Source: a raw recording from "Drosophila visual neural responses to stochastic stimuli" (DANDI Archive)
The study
The authors image motion-detection neurons in the optic lobe of living Drosophila by two-photon microscopy during visual stimuli. They alter ion channel expression in single cell types to ask how the timing of excitatory and inhibitory inputs relates to the speed tuning of direction-selective T4 (light-edge) and T5 (dark-edge) cells.

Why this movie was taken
It is one of many recordings, a female that is, by its label, a genetic control (Mi1 driver, no manipulation) for comparison with manipulated flies. T4 and T5 express GCaMP6f, brighter as calcium rises. Left: fluorescence, fixed contrast. Right: dF/F against each pixel's 25th percentile in this clip, black -51.6% to white +594.7%, dim pixels damped. The clip covers 0 to 59.69 s, the first 780 of 12762 raw frames, 4 averaged per frame (about 0.31 s each), so fast changes are blurred. Times assume 13 Hz; the series header says 3 Hz, taken as an error. The session included sine-wave gratings, but what was shown during this clip, and when, is not stored. Frames seem already motion-corrected, so black margins and jumps may be artefacts; horizontal stripes or uniform flicker are probably stray stimulus light. Bleaching is uncorrected. Scale not recorded; orientation may be rotated or mirrored. No structures are labelled.

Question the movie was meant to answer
Does calcium in T4 and T5 cells of a control fly change during the session, and if so where and when?

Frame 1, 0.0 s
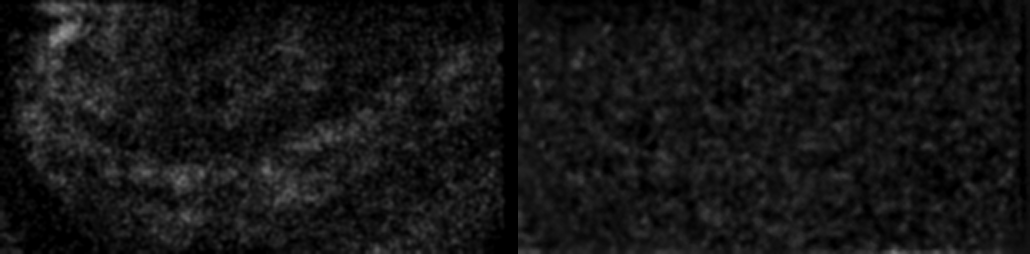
T4 and T5 neurons are the fly's first direction-selective motion detectors, and here they sit near resting calcium. In other work, T4 dendrites in the medulla compare light-edge signals from neighbouring points in the eye, combining cholinergic excitation, notably from Mi1 and Tm3, with offset, differently timed inhibition. T5 dendrites do the equivalent for dark edges in the lobula. Both send axons to the lobula plate, where four layers each receive terminals tuned to one of four directions. The study changes ion channels in single input types to shift that timing and asks whether speed tuning follows. In this fly Mi1 is, by its label, unaltered, so its responses should show the normal circuit.

GCaMP6f faintly outlines a curved band of neuropil with a second, weaker strand beside part of it, probably T4/T5 arbors in or near the lobula plate, though nothing is labelled. One end of the band is brightest, but that could reflect denser processes or more indicator as easily as higher calcium. The dF/F map is dark and grainy, with no layer or patch of terminals standing out, so there is no sign of a coordinated response. Whether a stimulus is on is unknown, and weak or brief activity could be lost in the noise.

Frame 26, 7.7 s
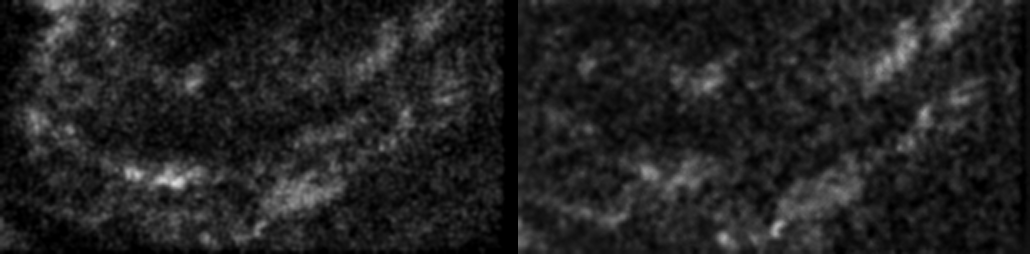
T4/T5 arbors go from rest to a coordinated calcium rise, consistent with synaptic drive opening calcium channels in many neighbouring cells together. GCaMP6f dF/F stays near baseline through 7.1 s, apart from faint, brief local brightening. At 7.4 s it rises first at mid-band and just outside it, and by 7.7 s along separate strands and patches toward one end. From 7.4 s the background also lifts throughout the frame, however bright the tissue, probably stray light from a brightening screen. A light edge entering view would explain both, and should drive T4 more than T5.

The rise is selective. Two roughly parallel strands toward one end, a stretch of mid-band and a small patch inside the curve brighten, while the neuropil between the strands changes much less. Such separation could reflect lobula plate layers with different preferred directions, or dendrites and terminals in different neuropils. A focal shift could also reveal new processes, so persistence matters. The arbors around the bend at the other end, brightest at rest, barely rise, which favours dense processes or more indicator there over high calcium.

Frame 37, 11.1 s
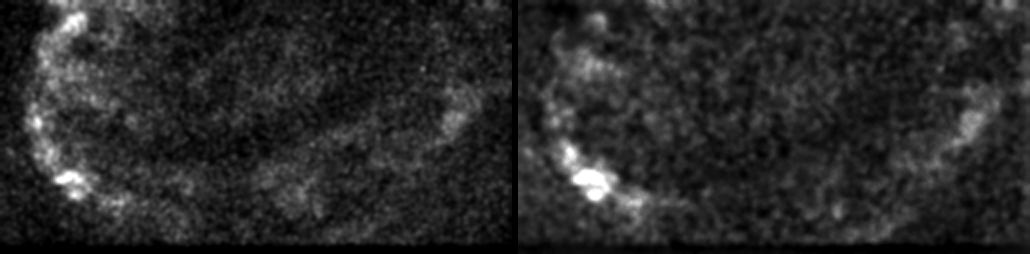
T4/T5 calcium activity moves from one set of arbors to another, as expected if synaptic drive reaches different retinotopic positions or direction-tuned layers in turn. The patch inside the curve is strongest at about 8.0-8.9 s, then fades by 9.8 s, and the mid-band stretch weakens after 8.3 s. A compact cluster just beyond mid-band takes over from about 8.9 to 10.5 s, while the outer strand toward the first active end outlasts them all and is still active at 11.1 s. GCaMP6f typically decays within a fraction of a second, so this staggered decline probably reflects drive ending at different times.

From 10.8 s the opposite end lights up, and by 11.1 s its strongest cluster is at the dF/F ceiling with raised raw fluorescence. The earlier weak response there was therefore not an inability to respond. A new motion direction recruiting another layer, or a stimulus crossing the retinotopic map, could explain the switch. The image edges also shift, so movement may exaggerate it. The background stays raised throughout, which suggests the screen remains lighter, but uniform light cannot make some arbors fade as others rise.

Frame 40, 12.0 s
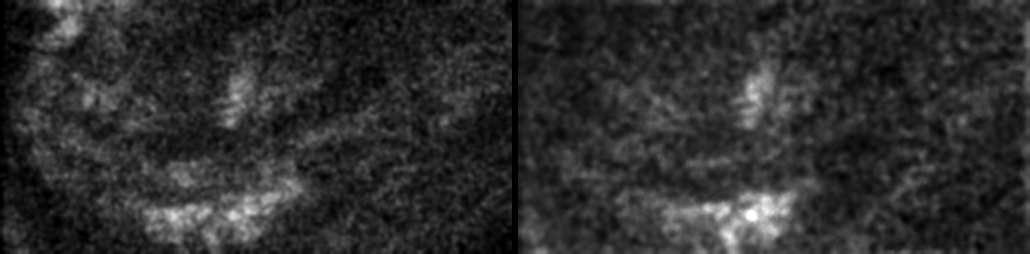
T4/T5 calcium activity now travels along the outer side of the curved band, as expected if a moving edge or wide bar drives neighbouring retinotopic columns in turn. GCaMP6f dF/F is highest near the end that lit at 11.1 s, then the peak advances at 11.4 and 11.7 s and reaches mid-band by 12.0 s, while the arbors behind it dim. Each group thus seems to be driven only briefly, its calcium being cleared after the drive passes. The inner stretch of mid-band that responded at 7.7-8.3 s stays quiet as the wave goes by beside it. So the two earlier explanations may both hold: a stimulus crosses the map, and only some arbors, perhaps one direction-tuned layer, follow it. The frame edges shift again, but a shift of the whole image would not move the peak along a band that stays roughly in place.

By 12.0 s the mid-band activity is also thicker, and a patch inside the curve brightens. This patch lies further toward the far end than the one lit at 7.7 s, so it probably belongs to different columns.

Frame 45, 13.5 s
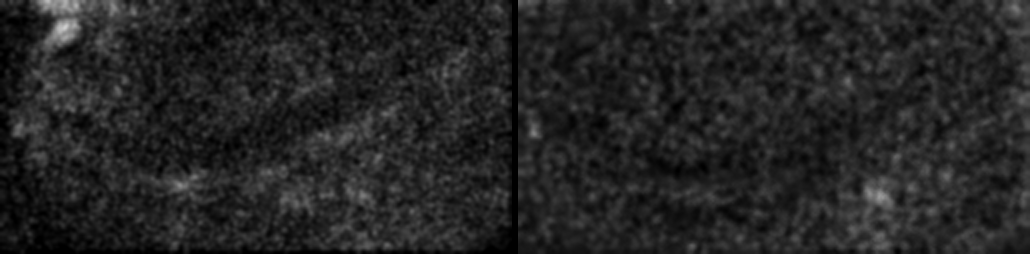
T4/T5 activity sweeps on past mid-band and weakens, as expected if a moving edge or bar is leaving the part of the eye mapped here. At 12.3 s the mid-band peak has moved further along and is strongest, while arbors toward the end that was active at 7.7 s begin to rise; by 12.6 s those arbors are among the brightest and mid-band is fading. GCaMP6f dF/F at the mid-band peak falls from near the ceiling to a small remainder in about 0.6-0.9 s, so drive probably ended promptly and calcium was cleared quickly.

The inner patch shifts in the same direction and spreads between 12.0 and 12.6 s. This parallel movement supports the idea that band and patch hold two retinotopic maps of the same visual space, probably in different neuropils or layers. By 13.2-13.5 s the main signal is a small cluster between mid-band and the far end. It lies next along the wave's path and rises as the arbors behind it empty, so it is probably the weakened wave itself. The background remains above its level before 7 s, so probably the screen stays lighter after the edge has passed. A spot at the image edge could be motion.

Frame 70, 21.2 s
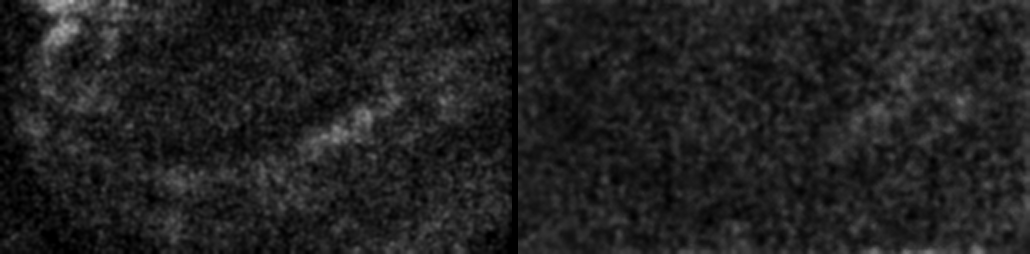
T4/T5 neurons stay near resting calcium for most of this interval, which suggests that moving visual drive has stopped. Before that, the cluster left at 13.5 s fades while a weaker, broader patch lies outside the main band and shifts further along between 13.8 and 14.8 s. Its steady progress in the earlier direction suggests the last of the wave, probably in the outer arbors.

From 16.0 to 20.0 s no arbor stands out in GCaMP6f dF/F, although the map sits about 30 percentage points higher than before 7 s. The offset is nearly the same over bright and dim tissue, so it is probably stray light from a screen left bright rather than calcium. The cells' silence under it fits motion detectors, which in other work respond to moving edges and little to steady light, and it argues against strong, continuous spontaneous firing.

By 21.2 s the arbors between mid-band and the end active at 7.7 s brighten modestly, with a small spot beside them, while the background starts to dim. A dark edge entering view could explain both, although a slight focus change could also contribute.

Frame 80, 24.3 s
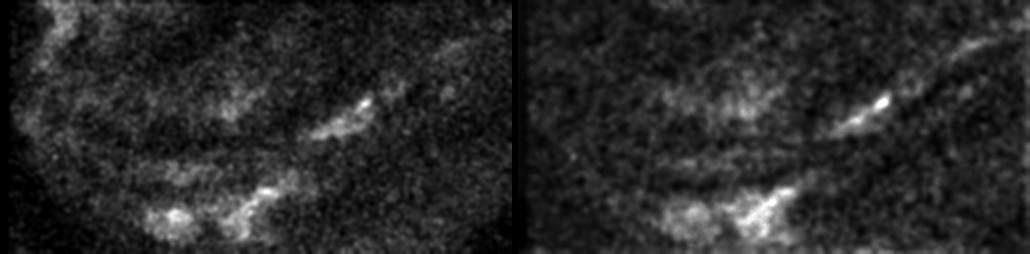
T4/T5 neurons respond to a new moving stimulus, and a second wave of drive crosses the retinotopic map. First, the modest rise at 21.2 s strengthens at 21.8-22.2 s in two clusters from mid-band toward the far end and the spot beside them, then mostly fades by 22.8 s.

From 23.1 s, GCaMP6f dF/F rises along the outer side of the band near the end that lit at 11.1 s. The peak advances toward mid-band by 23.7 s, is strongest there at 24.0 s and lies further along at 24.3 s, with raw fluorescence rising too. A diffuse inner patch shifts the same way. This repeats the earlier sweep's direction, outer position and paired movement. The background, however, dims from 21.2 s to about 23 s, whereas it brightened before the first sweep. A dark edge moving the same way would fit, so T5 cells probably carry this wave where T4 carried the first.

One cluster between mid-band and the far end is active from about 21.5 s, never fully empties and is strong in place from 23.1 to 24.3 s. Its cells may receive more sustained drive, perhaps in another direction layer, though the frame edges shift and a focus change could contribute.

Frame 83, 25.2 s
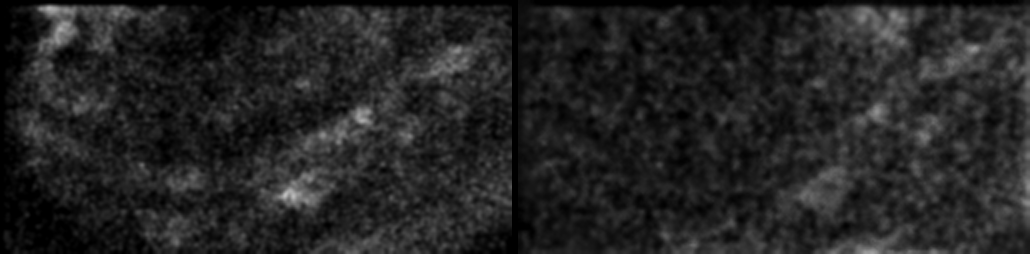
T4/T5 neurons carry the second wave past mid-band, then drop most of their calcium as the drive passes. By 24.6 s GCaMP6f dF/F on the outer side of the band has moved further along. By 24.9 s the arbors behind it are dim while a compact cluster just beyond mid-band stays bright, and by 25.2 s this cluster has fallen to a faint residue within about 0.3 s. The band's arbors remain visible in raw fluorescence, so calcium clearance probably explains much of this, although the frame edges shift and some focus change is possible.

The inner patch breaks up, and weaker signal appears further along in the same direction, extending the paired movement. At the far end calcium is rising at 24.9 and 25.2 s as mid-band empties, which fits the wave arriving there late and weakened.

The cluster that had stayed bright in place does not end before the wave. It dips at 24.6 s, is bright again at 24.9 s and falls at 25.2 s, together with its neighbours. Its drive was therefore longer but still transient, and it may have stopped as the same edge went by.

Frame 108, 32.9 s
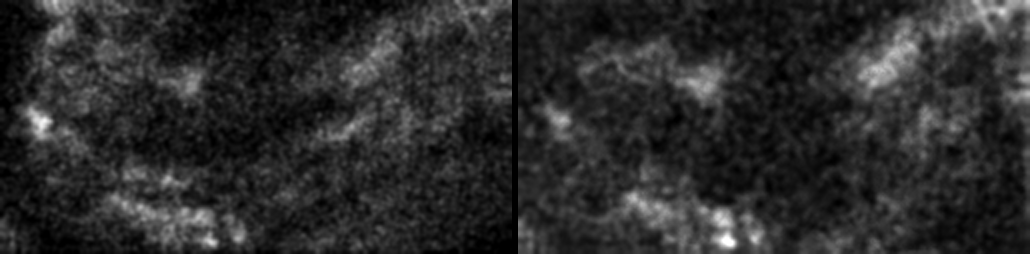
T4/T5 neurons let the second wave run out at the far end, rest for several seconds, then enter another strong response. GCaMP6f dF/F at the far end peaks at 25.5 s and clears by 26.5 s. Over the same seconds the background falls back to its level before 7 s, as if the screen had gone fully dark. Through 31.7 s no arbor stands out although the band stays visible in raw fluorescence, so the cells are quiet under steady dark, as they were under steady light.

From 32.0 s the background lifts again, as it did at 7.4 s, and between 32.3 and 32.9 s calcium rises at several separate sites: outer arbors between the end that lit at 11.1 s and mid-band, a spot nearer that end, the inner patch, and a strand beside the band toward the far end. Raw fluorescence rises at most of them. A second light edge is the likeliest cause, which again favours T4. The pairing of outer band and inner patch resembles the second wave, while the far strand responds simultaneously, which suggests another direction layer. No sweep can be inferred yet, and a focus or edge shift may contribute, especially at the far margin.

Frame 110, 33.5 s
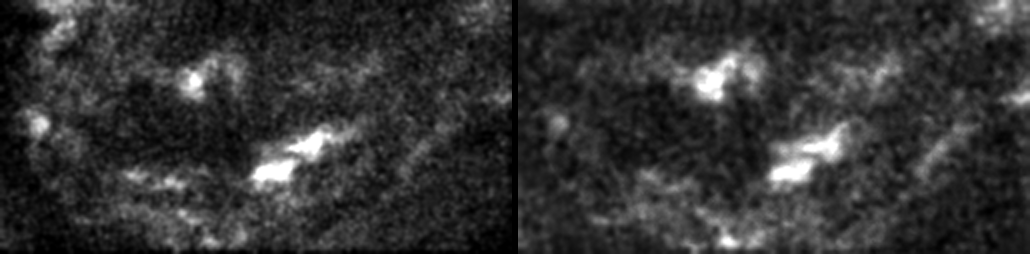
T4/T5 activity spreads to another set of arbors within about 0.6 s, as expected if the visual drive reaches new retinotopic positions or a differently tuned layer. Between mid-band and the far end, GCaMP6f dF/F is near rest at 32.9 s, moderate at 33.2 s and at the ceiling at 33.5 s, in two adjacent clusters that are also strong in raw fluorescence. The strand beside the band peaks around 32.9-33.2 s, then dims. The outer arbors lit at 32.9 s fade only partly, so their drive overlaps the new activity. The background is still rising, as before, but uniform light cannot produce these opposite local changes.

The rising signal extends back toward mid-band, opposite to the earlier sweeps, whereas the inner patch strengthens and spreads toward the far end. This complicates the simple picture of two maps moving together. Several edges, or layers with different preferred directions, could explain it. With only two steps, growth of a local response or a focus change could mimic movement.

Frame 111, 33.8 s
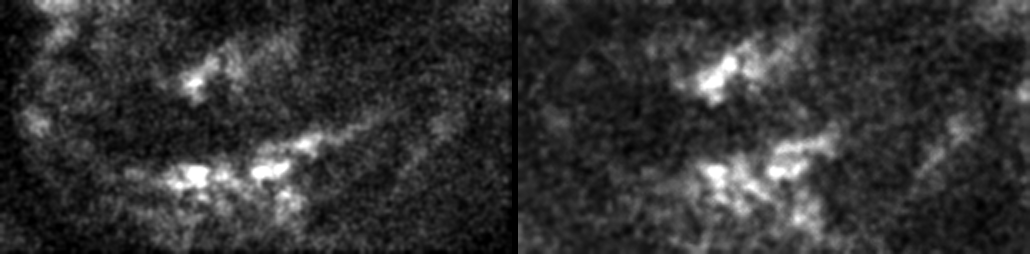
T4/T5 neurons extend this response into mid-band, so drive is now reaching several neighbouring groups at once rather than passing cleanly from one to the next. GCaMP6f dF/F, low at mid-band at 33.5 s, is near the ceiling in a compact cluster there by 33.8 s, with raw fluorescence rising too. The two clusters toward the far end dim only partly, so their drive or remaining calcium overlaps the new activity.

On the outer side of the band, the arbors still active at 33.5 s fade while patches further toward the far end brighten, which matches the direction of the earlier sweeps. The inner patch also stretches that way. The spread into mid-band could therefore be backward movement from the far clusters, or a forward-moving edge arriving behind them. A grating with several edges, or layers with different timing, would fit this mixture better than one bar. A slight focus change may contribute, but the opposite local changes argue against uniform stray light.

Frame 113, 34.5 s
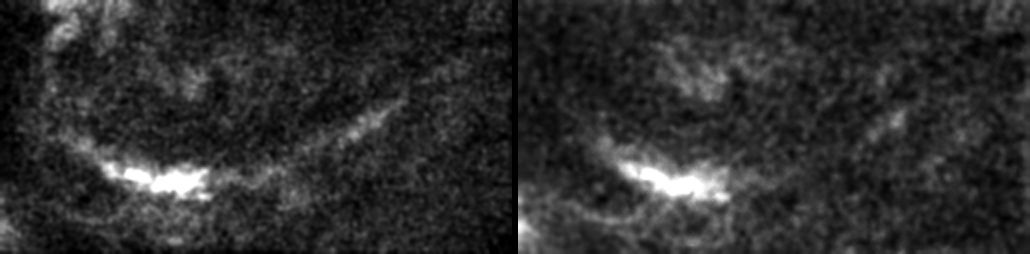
T4/T5 activity now moves backward along the band, which probably means visual drive is crossing the retinotopic map opposite to the earlier sweeps. By 34.2 s the mid-band arbors saturate the GCaMP6f dF/F scale, while the two clusters toward the far end fall close to baseline. By 34.5 s the strong signal reaches toward the end that lit at 11.1 s, though part of the mid-band stays bright. With the order from 33.2 s, this favours true backward movement over the forward-moving edge proposed at 33.8 s.

This wave also uses different arbors. Its peak runs along the inner strand of the band, whereas both forward sweeps ran along the outer side, and the outer arbors lose most of their signal by 34.2 s. Two adjoining strands that each follow one direction are what neighbouring lobula plate layers for opposite motion would produce; in other work layers 1 and 2 prefer front-to-back and back-to-front motion [PMC5582866]. Which layers these are is not identified. The inner patch fades and its faint remainder shifts the same way as the wave, so the two maps appear paired again. The edges shift, so a focus change may contribute, yet it would not readily produce this ordered progression.

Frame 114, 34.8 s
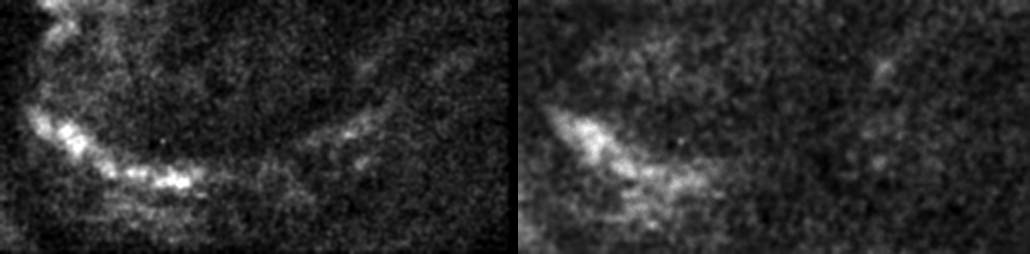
T4/T5 neurons carry the backward wave to the end of the band that lit at 11.1 s, while calcium falls in the arbors it has just crossed. GCaMP6f dF/F rises at that end, which was only faint at 34.5 s, and the stretch toward mid-band drops from the scale's ceiling to a moderate, broken signal within about 0.3 s. Drive has probably left those cells, with residual calcium still being cleared. This continues the order seen since 33.2 s and strengthens the case for motion opposite to the earlier sweeps.

The peak is weaker on arrival. Resting fluorescence at this end is no higher than at mid-band, so a larger baseline does not explain the smaller fractional change. The drive may be weakening toward the edge of the stimulated field, or fewer of the responding terminals may lie in this plane. The inner patch becomes diffuse and its remainder lies further toward the same end, loosely keeping the pairing. Small spots toward the far end are too faint to call a new response, and a slight tissue shift may contribute.

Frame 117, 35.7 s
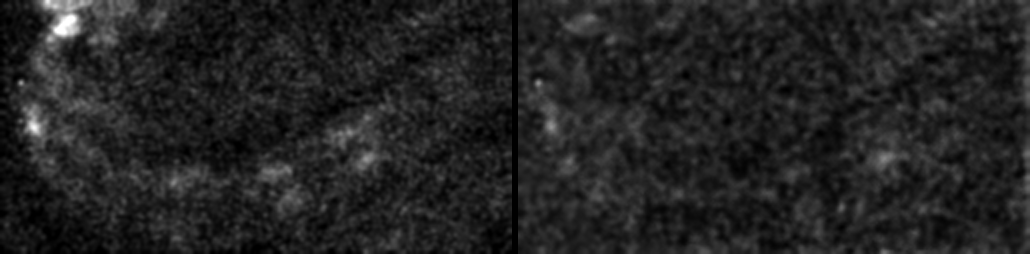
T4/T5 neurons finish the backward wave and return most of the band to rest, as expected once a moving edge leaves the visual field mapped here. GCaMP6f dF/F narrows to the arbors at the extreme end by 35.1 s, holds there at 35.4 s and is only a faint residue by 35.7 s, while the stretch behind empties first. Clearance in that order means the drive ended in sequence, rather than switching off everywhere at once.

A weaker signal just outside the wave's path also retreats toward this end as it fades. This slightly tempers the idea of two layers with opposite preferences: the outer arbors may respond weakly to backward motion, or include processes of more than one layer. The inner patch disperses too. Just around the bend, arbors already bright at rest show strong raw fluorescence but only modest dF/F, perhaps a weak continuation of the wave or a focus change. A spot between mid-band and the far end comes and goes in one place, at 35.1 and again at 35.7 s, so it may be a small local response beginning there.

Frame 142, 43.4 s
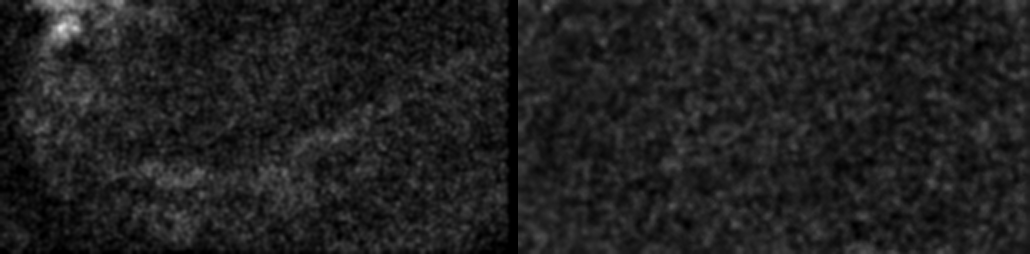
T4/T5 neurons complete their return to resting calcium and then stay quiet, as expected if effective visual drive has stopped. One exception is the spot between mid-band and the far end. It grows from 35.7 s, reaches the GCaMP6f dF/F ceiling at 36.3 s and fades in place by about 38 s, long after the wave left the band. Few processes seem to be involved, so this is probably sustained or spontaneous activity in one or a few cells.

The residue at the end that lit at 11.1 s weakens by about 38 s. Around the bend a modest signal comes and goes through 39.1 s and returns faintly near 40.6-41.5 and 44 s in earlier or later traces of the same arbors. It often rises when the frame edge shifts, so movement of bright tissue explains it at least as well as calcium.

From 39.4 s no other response stands out and the band stays visible in raw fluorescence. The whole map is again about 30 percentage points above the level seen in the dark, much as at 16-20 s, so the screen was probably left bright. T4/T5 cells are therefore silent under steady light for a second time.

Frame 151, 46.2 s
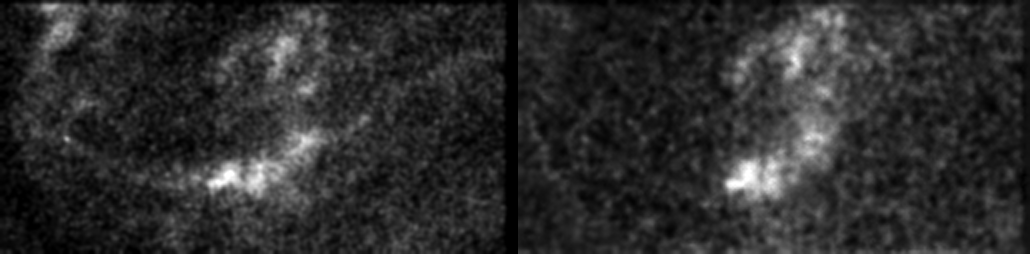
T4 and T5 neurons stay near rest until 44.9 s, apart from faint traces that coincide with frame-edge shifts, then begin a second backward wave, as expected if an edge or bar crosses their retinotopic map opposite to the first two sweeps. At 45.2 s GCaMP6f dF/F rises abruptly in the band toward the far end and in a larger patch inside the curve. Both signals lie closer to mid-band by 45.5 s and reach it by 46.2 s, with the band near the scale's ceiling and the arbors behind it dim again.

Band and inner patch advance nearly side by side, the clearest support so far for two maps of the same visual space, probably in different neuropils or layers. The wave also starts nearer the far end and is less mixed than the one at 33.5 s, so a single moving edge explains it more easily. The outer arbors brighten only faintly, consistent with a weak response to this direction. Tissue shift cannot readily explain this order.

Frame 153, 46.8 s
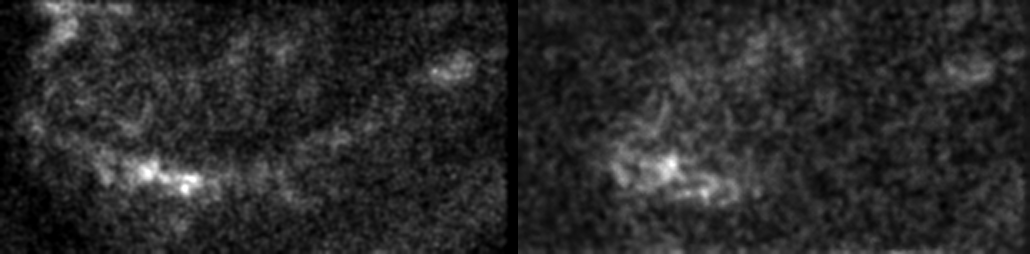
T4 and T5 neurons carry the second backward wave past mid-band toward the end that lit at 11.1 s, as expected if one edge drives successive retinotopic columns and each clears its calcium once it has passed. The GCaMP6f peak advances at both 46.5 and 46.8 s, while the arbors near the ceiling at 46.2 s are close to baseline about 0.6 s later. The peak follows the inner strand of the band, as in the first backward wave and unlike both forward ones, which supports a layer tuned to this direction. Its dF/F again weakens along the way, although resting fluorescence does not increase along this stretch, so weaker drive or fewer terminals in the plane is more likely than a baseline effect.

The inner patch shifts the same way by 46.5 s, then largely fades by 46.8 s, leaving diffuse signal. The paired maps thus part in strength, perhaps because the inner map's next processes lie outside this plane.

Near the far end, a separate cluster brightens by 46.8 s, with modest dF/F. A following edge could be entering the map, but a focus change remains possible.

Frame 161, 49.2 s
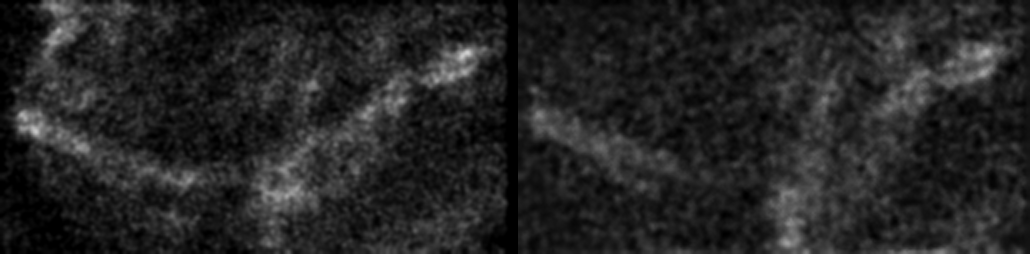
T4 and T5 neurons finish the second backward wave, then a different set of arbors responds, as expected if one edge leaves part of the map and drive reaches other positions or layers. The GCaMP6f dF/F peak nears the end that lit at 11.1 s by 47.1 s and its extreme tip by 47.4-47.7 s, then fades. A modest signal lingers along that stretch beyond GCaMP6f's usual decay, suggesting weak continuing drive or a small focus change.

The background drops over 46.8-48.0 s to below its level before this wave, so the screen is probably darkening behind a dark edge. That would make this a T5 response, where the first backward wave, which came with brightening, was probably T4.

The cluster near the far end stays in place throughout, peaking at 47.4 s, dimming at 48.0-48.3 s and then recovering, so it was probably not a following edge.

From 48.6 s, calcium rises moderately in the arbors from the far end toward mid-band, an outer mid-band patch and an inner strand, and it persists at 49.2 s. Nearly simultaneous onset without a sweep recalls 7.7 s; perhaps part of the stimulus moves across the imaged slice rather than along it. The sharper raw outline means focus may contribute.

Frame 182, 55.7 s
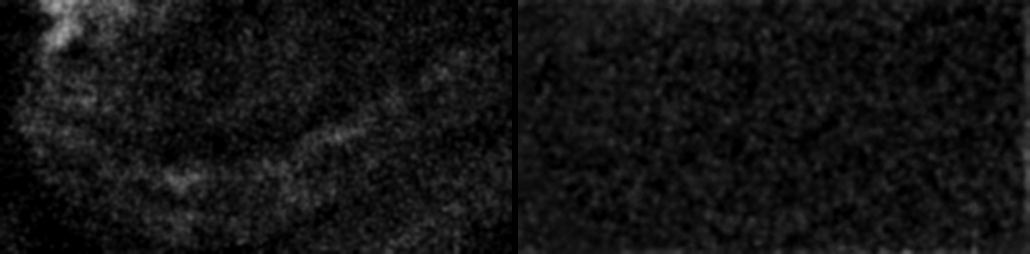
T4 and T5 neurons complete this response at the far end, then return to resting calcium and stay there. At 49.5-49.8 s two clusters near the far end become the brightest arbors, and a thin trace appears along the band, partly because the frame shifts. By 50.5 s GCaMP6f dF/F is gone from the outer mid-band patch and inner strand, and the two clusters and the lingering signal at the opposite tip are fading. Almost all has cleared by 51.4 s, and from 53.5 to 55.7 s the map is flat.

The background falls to its lowest level over 50-52 s, so the screen has probably gone fully dark again, as at 26-27 s after the second forward wave. The thin mid-band outline persists in raw fluorescence, so low calcium explains most of the quiet. The tip's slower decline suggests drive ended later there.

The stimulus seems scheduled. Responses began near 7, 21, 32 and 45 s, alternately with brightening and dimming, and other control flies in this dataset show the same light changes at the same times. The first two waves ran forward and the next two backward, as expected if a light and then a dark edge moved each way.

